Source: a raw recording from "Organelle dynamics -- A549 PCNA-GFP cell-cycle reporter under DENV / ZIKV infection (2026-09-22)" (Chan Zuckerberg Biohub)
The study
Live A549 human lung adenocarcinoma cells, endogenously tagged with PCNA-GFP, were left uninfected or infected with Dengue or Zika virus at MOI 5 (70,000 cells seeded per well) and imaged in 3D on the mantis correlative label-free and light-sheet microscope. The collection pairs label-free images with a cell-cycle reporter under infection.

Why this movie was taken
It is one of 28 fields of the uninfected control, for comparison with the infected wells; it was not chosen for any event. Fields of one well may overlap, so they are not independent replicates. Left: PCNA-GFP in white, a reporter of DNA replication foci and S phase. Right: label-free phase of the same field, one plane. There are 91 frames, 30 min apart, from 3 to 48 h after the other wells were infected; 0.227 µm per pixel. Fluorescence is a projection that may not span the whole cell depth, reduced in size, with fixed contrast and gamma 0.55; the brightest parts can saturate. Bleaching, drift and focus are uncorrected. Virtual stains are not shown.

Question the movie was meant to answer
How do the PCNA signal, cell-cycle state and appearance of uninfected cells behave over about 45 h, as a reference for the infected wells?

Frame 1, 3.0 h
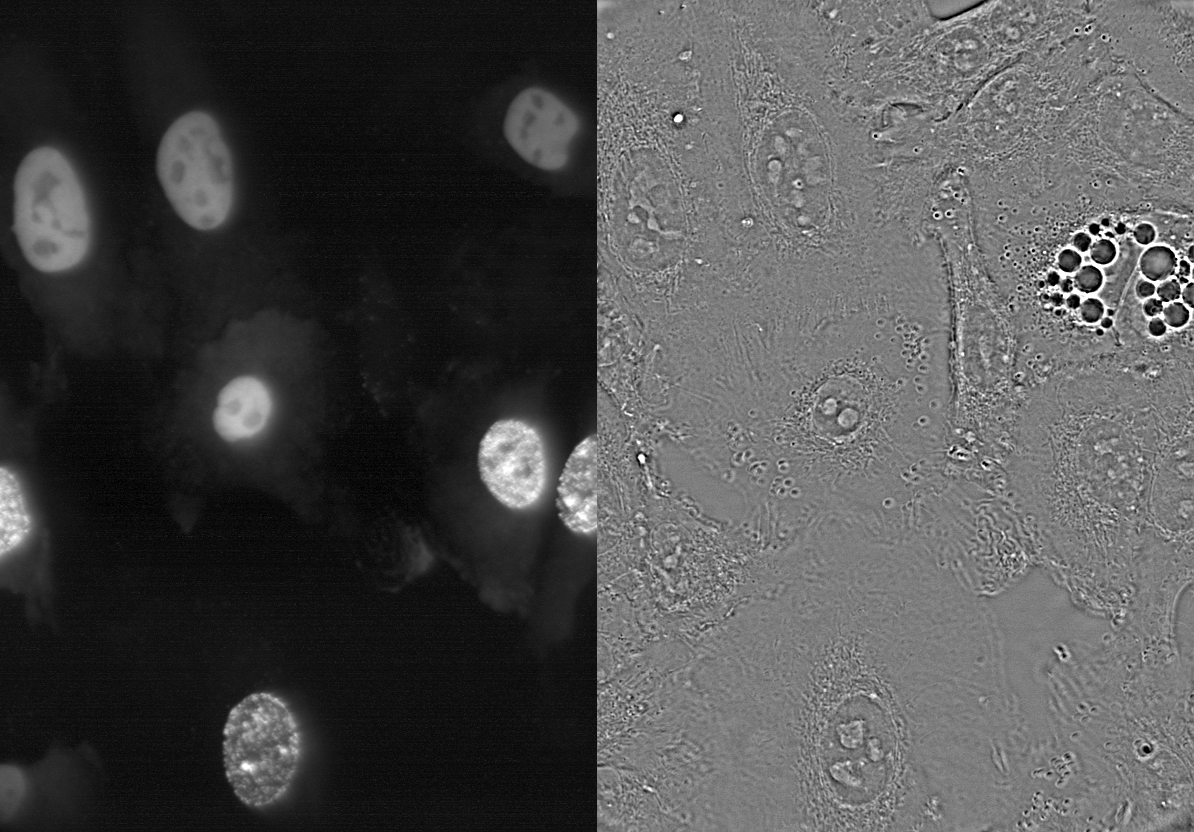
These A549 lung adenocarcinoma cells are cycling unsynchronised, and at least four of the labelled nuclei are copying DNA as the movie opens. PCNA is the sliding clamp that holds polymerases on DNA. Outside S phase it is mostly free in the nucleoplasm, whereas during replication it is loaded at clusters of forks, so the tagged protein gathers into foci.

Two neighbouring nuclei, one at the field margin on the opposite side and the lowest full nucleus all carry such foci. One neighbour has fine, dense foci over a bright nucleoplasm, which suggests early to mid S. The lowest nucleus has coarser, separate foci with a few bright clusters, probably mid to late S. The other labelled nuclei hold smooth PCNA that is excluded from the nucleoli, which the phase image shows as dense bodies. They are in G1 or G2: the small central nucleus is perhaps G1, and the larger oval ones could be G2, but size alone cannot settle this.

Several cells visible in phase lack clear nuclear PCNA-GFP; they may be untagged, express little PCNA, or lie outside the projected depth. Two adjoining clusters of large round droplets or vacuoles, separated by a cell boundary, probably belong to two neighbouring cells, without any virus present. The coming hours test how normal cells move through S phase and mitosis, the baseline for the infected wells.

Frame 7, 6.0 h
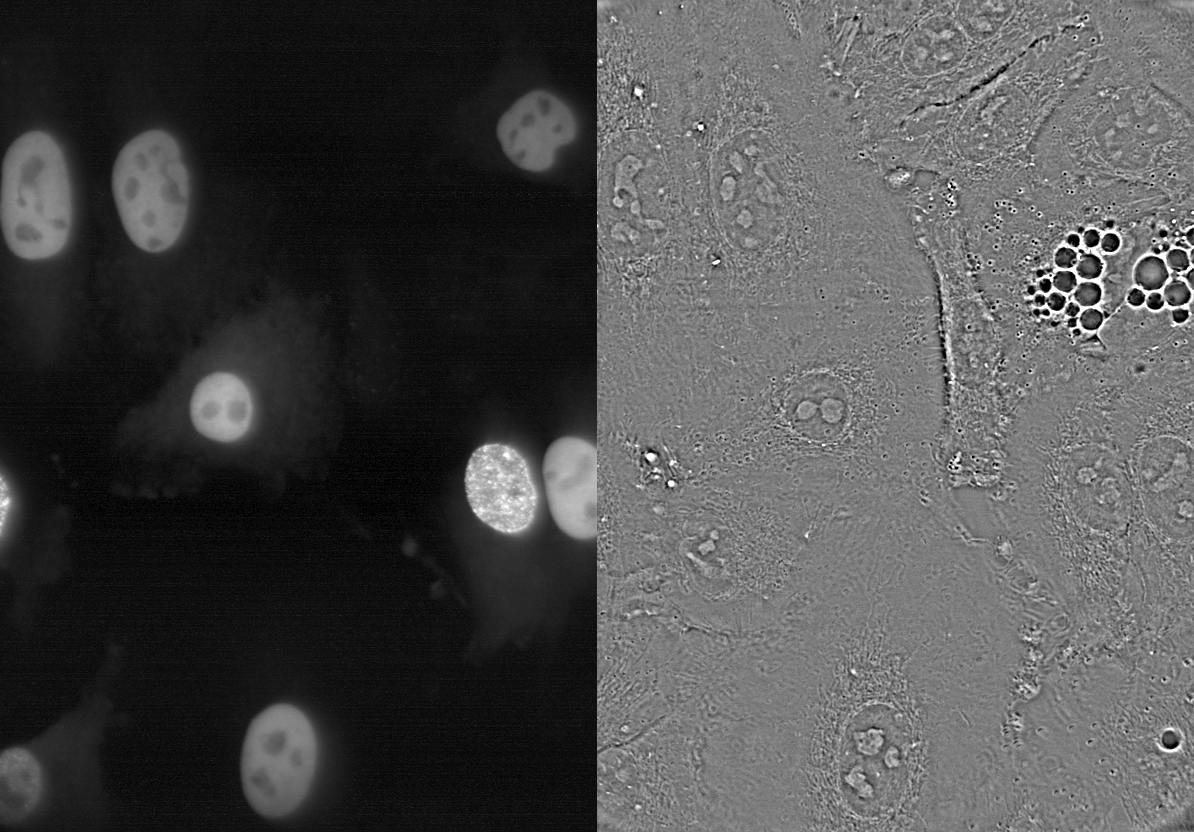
Two cells finish almost all their replication in this interval and pass toward G2. The lowest nucleus has coarse, well-separated PCNA foci at 4.0 h and mostly smooth PCNA by 4.5 h; the S-phase nucleus at the field margin makes the same change between 4.5 and 5.0 h. Most forks therefore finish within one 30 min step, but not all: small foci persist, mainly at the rim, until about 5.5 h in the lowest nucleus, and a few remain in the marginal nucleus at 5.0-5.5 h, probably the last heterochromatin to be copied. Clamps are then unloaded, which in other human cells depends largely on ATAD5 [PMC6546911], and PCNA spreads through the nucleoplasm but stays out of nucleoli. This supports the earlier mid-to-late S reading.

The marginal cell's neighbour keeps replicating; its nucleoplasmic haze resolves into more distinct puncta, probably a move toward mid S. The nucleus in the lower corner turns finely textured by 6.0 h and may be entering S, though it is small and dim. The small central nucleus enlarges slightly without foci, compatible with G1, while the large ovals stay smooth and unresolved between G1 and G2. No labelled cell divides.

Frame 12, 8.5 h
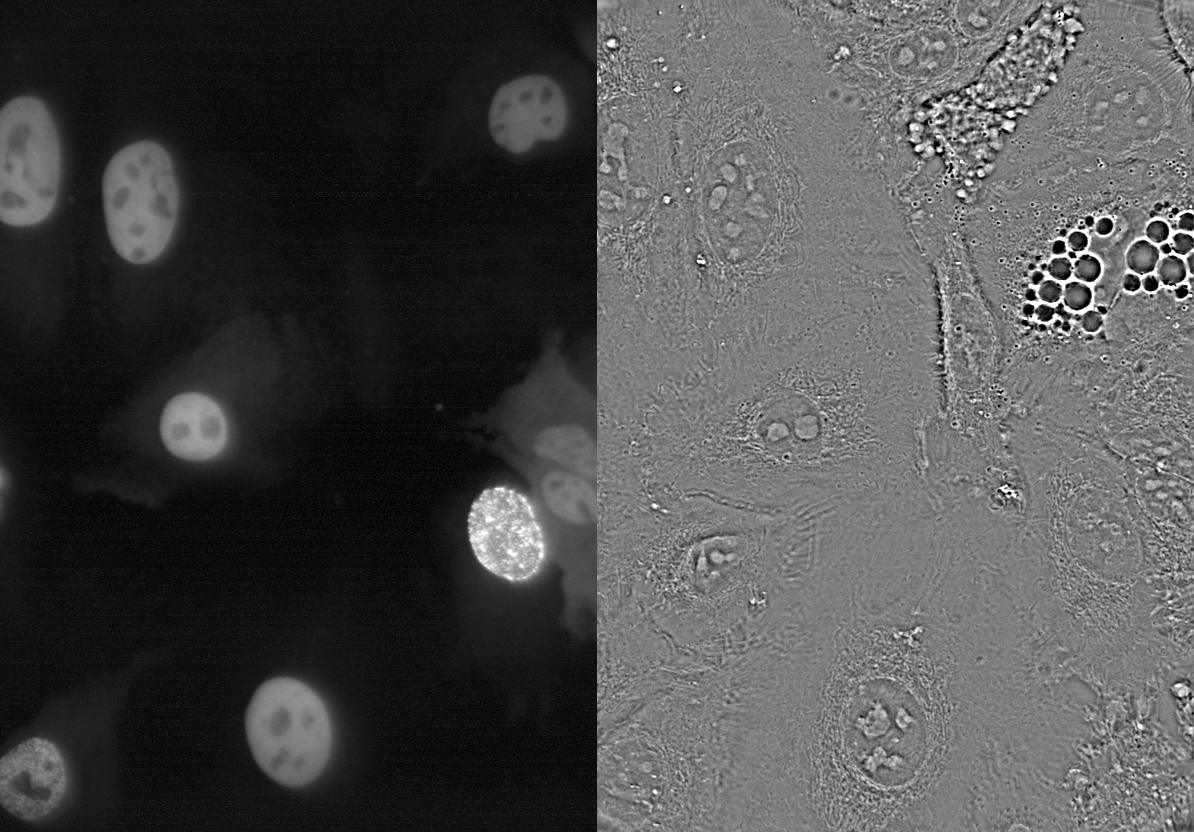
The labelled marginal cell, which left S phase at about 5 h, has probably divided after a G2 of only about 2 h. Its neighbourhood retracts in phase at 7.0 h, and PCNA there is diffuse through a cell body at 7.5 h. By 8.0-8.5 h, two smaller, dimmer nuclei with nucleoli sit in spreading cytoplasm that still holds PCNA. This fits envelope breakdown releasing free PCNA and the new G1 nuclei re-importing it, although mitosis itself is largely outside the field.

The neighbour stays in S phase, and its foci now also line the nuclear rim, a mid-S pattern as peripheral heterochromatin replicates. The lower-corner nucleus has distinct foci from 6.5 h, confirming S phase. The lowest nucleus remains smooth about 3 h after its last foci faded, so G2 length varies between cells.

A cell without clear PCNA-GFP near the droplet-filled pair also divides. It contracts at 7.0 h, is two rounded bodies by 7.5 h, and both bodies bleb heavily from 8.0 h, so this blebbing follows cytokinesis rather than starting a death. Another such cell, in the opposite lower corner, retracts on long fibres at 7.0 h, blebs at 8.0 h and is already flattening by 8.5 h; division is likely, but it lies partly outside the field.

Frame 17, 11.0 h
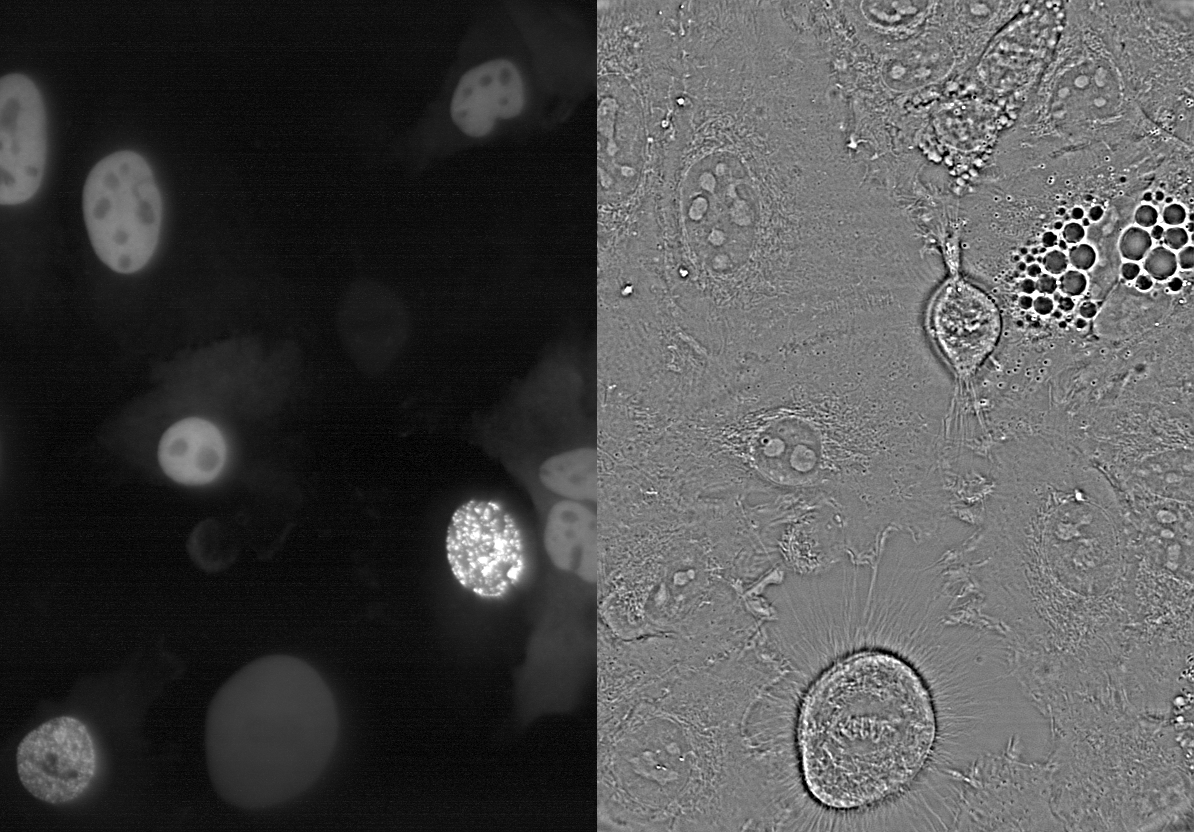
The lowest cell enters mitosis after a G2 of about 5-6.5 h, roughly three times as long as that of the marginal cell. Its nucleus still holds PCNA at 10.5 h. By 11.0 h the envelope has broken down, and PCNA fills the rounded cell evenly and more dimly because the same pool is now diluted. Phase shows a central band of chromosomes, a metaphase plate, while retraction fibres keep the cell tethered to its old adhesion sites. This cell supports envelope breakdown as the source of the marginal cell's diffuse PCNA.

The spindle-shaped cell beside the droplet-filled ones also rounds up abruptly, with faint diffuse PCNA-GFP, so it is probably entering mitosis too.

The marginal cell's neighbour has been in S phase for at least 8 h; its foci become fewer and coarser, with a large cluster at one edge, suggesting progress toward late S. The lower-corner nucleus keeps replicating. The upper pair of PCNA-poor daughters spreads only slowly and still carries blebs 3.5 h after separating, whereas the lower-corner cell has long since flattened; neither shrinks or fragments, which argues against apoptosis.

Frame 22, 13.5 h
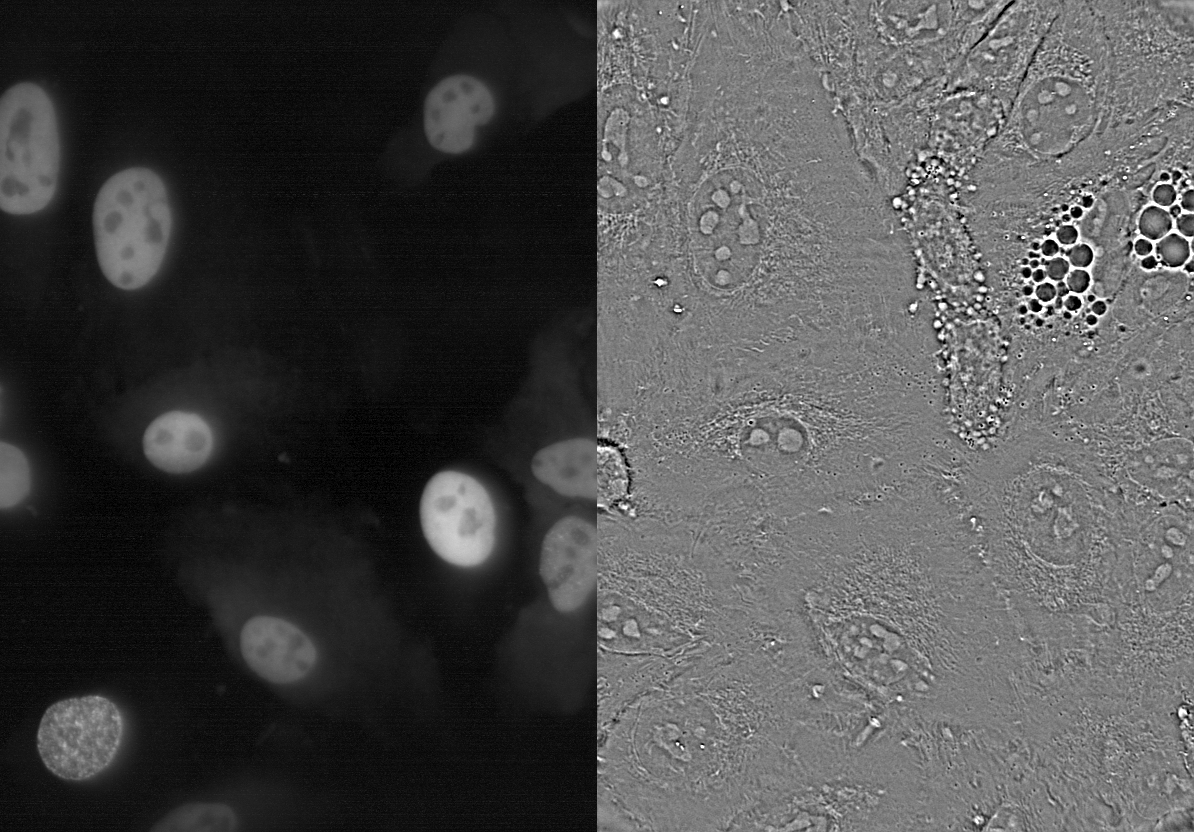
The lowest cell divides and its daughters enter G1. Its envelope was intact at 10.5 h, yet at 11.5 h two flattening daughters are joined only by a narrow bridge and each already has a nucleus concentrating PCNA, so breakdown through cleavage took under 1 h. One daughter stays in view near the division site; the other settles at the lower margin. Both nuclei then enlarge and brighten with clear nucleoli, probably by re-importing PCNA, though cell spreading also thins the cytoplasmic signal.

The spindle-shaped cell splits by 11.5 h, confirming mitosis. Its daughters elongate while blebbing heavily, and are still blebbing at 13.5 h, as the earlier dividing PCNA-poor cell did.

The marginal cell's neighbour finishes bulk replication between 12.0 and 12.5 h, after at least 9 h in S phase. A few tiny peripheral foci persist, down to about one at 13.0 h and none by 13.5 h, a lingering finish like that of the first two cells. It is now in G2. One of the marginal cell's two probable daughters shows its first faint foci at 13.5 h. The lower-corner nucleus keeps replicating; the small central nucleus still lacks foci. A rounded cell filled with PCNA at the opposite margin may be in mitosis.

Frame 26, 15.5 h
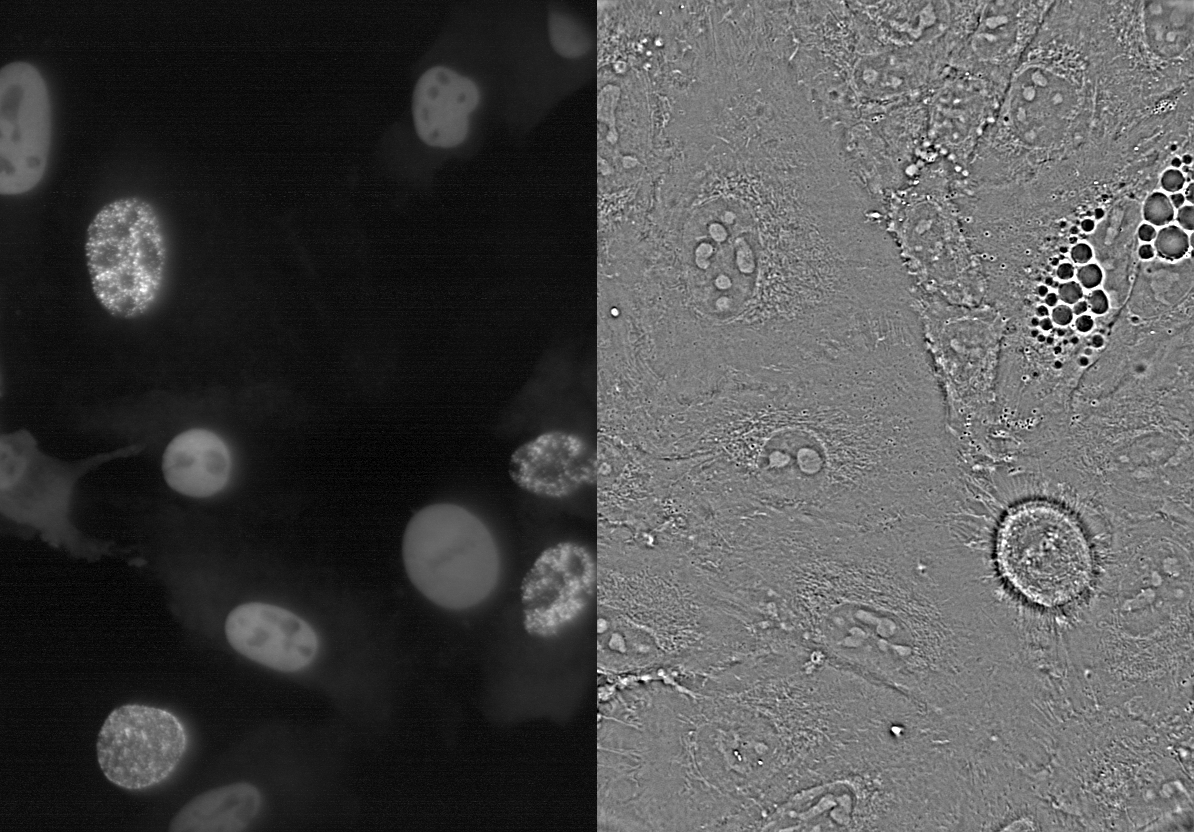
Three nuclei cross from G1 into S phase. The marginal cell's two probable daughters start within about 1.5 h of each other: one has faint foci at 13.5 h and many by 14.0 h, and its sister is smooth at 14.5 h but punctate by 15.0 h, some 6 and 7.5 h after division. Such close timing suggests inherited regulators, perhaps CDK2 activity or p21 level, but one pair cannot show this. The upper large oval nucleus is smooth at 15.0 h and full of bright foci at 15.5 h, as its free PCNA loads onto replicating DNA. It was therefore in G1, not possibly G2 as first suggested, for at least 12 h.

The marginal cell's former neighbour enters mitosis between 15.0 and 15.5 h, after a G2 of only 2-3 h. Its rounded body fills with diluted PCNA, leaving a dark bar where the aligned chromosomes exclude it.

The opposite-margin rounded cell respreads by 14.0 h and shows a nucleus by 14.5 h, supporting mitotic exit. The spindle-shaped cell's daughters largely stop blebbing and flatten with intact nuclei, arguing against apoptosis.

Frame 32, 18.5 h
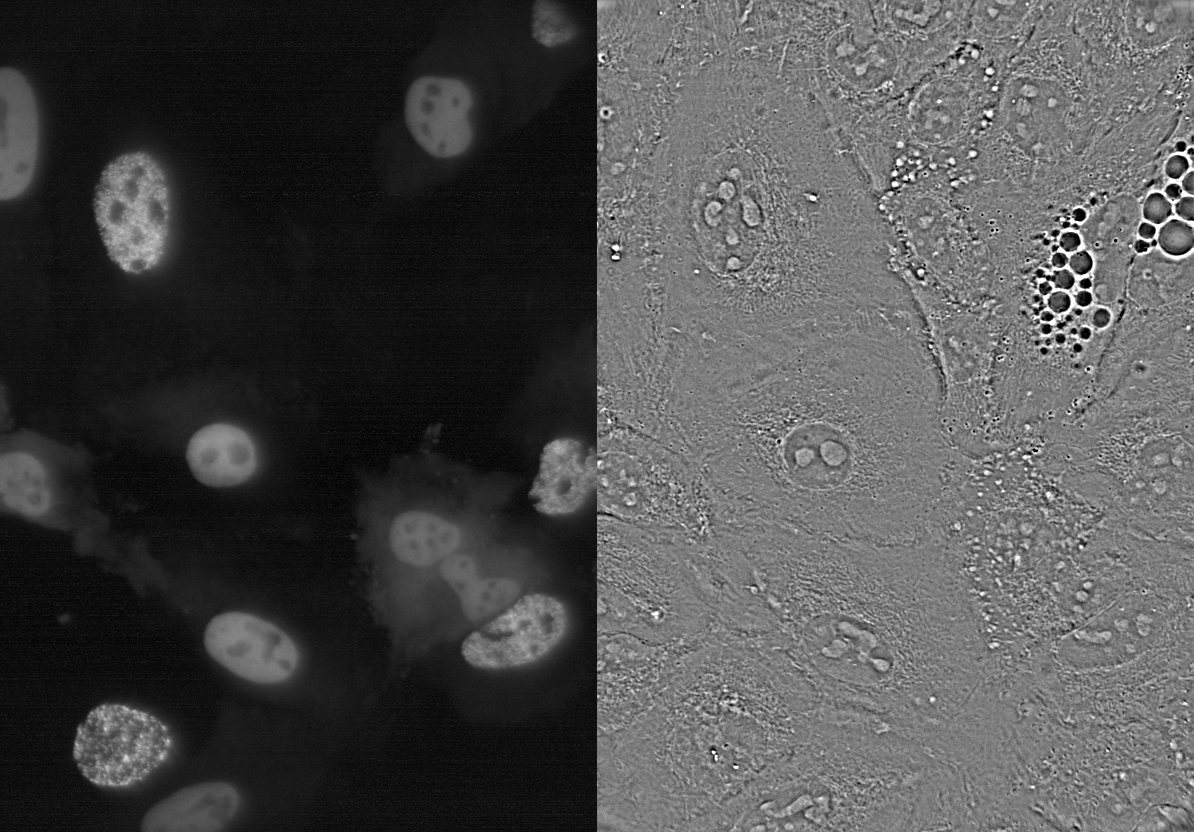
The former neighbour completes division: its metaphase plate at 15.5 h gives way to two separate, heavily blebbing daughters by 16.0 h. By 16.5 h faint nuclei concentrate PCNA, and they brighten with clear nucleoli as the cytoplasm spreads and dims. This fits envelope closure and re-import in early G1. Blebs largely subside by 17.0-17.5 h, probably as the cortex regains attachment and adhesions form, again supporting division rather than apoptosis.

One daughter nucleus is rounded, but its sister becomes constricted into connected lobes by 17.5 h and remains so. Uneven envelope reassembly, a segregation error or mechanical squeezing could explain this; PCNA retention argues against gross rupture.

The marginal cell's daughters and upper oval nucleus remain in S phase. The lower-corner nucleus, replicating for about 12 h, develops coarser foci, suggesting later S. A nucleus at the upper margin is smooth at 15.5 h and textured from 16.0 h, so it enters S. The opposite-margin cell now has a distinct nucleus with nucleoli, consistent with G1; the small central nucleus remains without foci.

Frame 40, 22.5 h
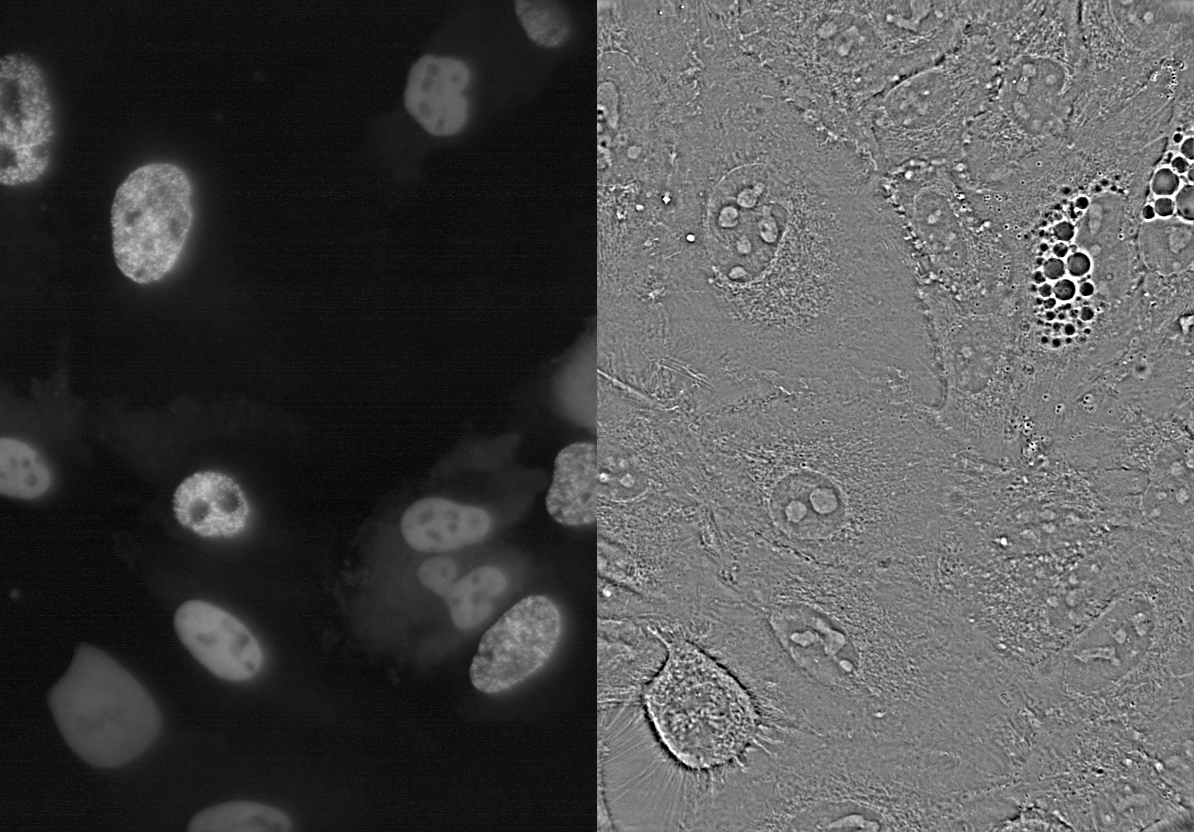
The lower-corner cell finishes S phase and moves quickly into mitosis. By 20.0 h its PCNA sits in large, bright foci over a depleted nucleoplasm, as expected when late heterochromatin replicates. Fewer foci remain at 20.5 h, and by 21.0 h PCNA is almost entirely smooth, ending an S phase of about 15 h that began near 6 h. Its nucleus is still distinct at 22.0 h, but by 22.5 h the cell has rounded on retraction fibres and diluted PCNA fills it, so its envelope has broken down after a G2 of only 1-2 h. No plate is clear, so this is probably prometaphase.

The small central nucleus starts replicating by about 19.5 h, confirming G1 for at least 16 h. Its early foci are already fairly coarse, so focus size alone does not stage S phase. The large oval nucleus at the margin is smooth at 20.5 h and punctate by 21.0 h, so it had also been in G1.

The marginal cell's daughters and the upper oval nucleus keep replicating. The lobed daughter nucleus stays constricted yet retains PCNA, so its abnormal shape is not a brief stage of reassembly.

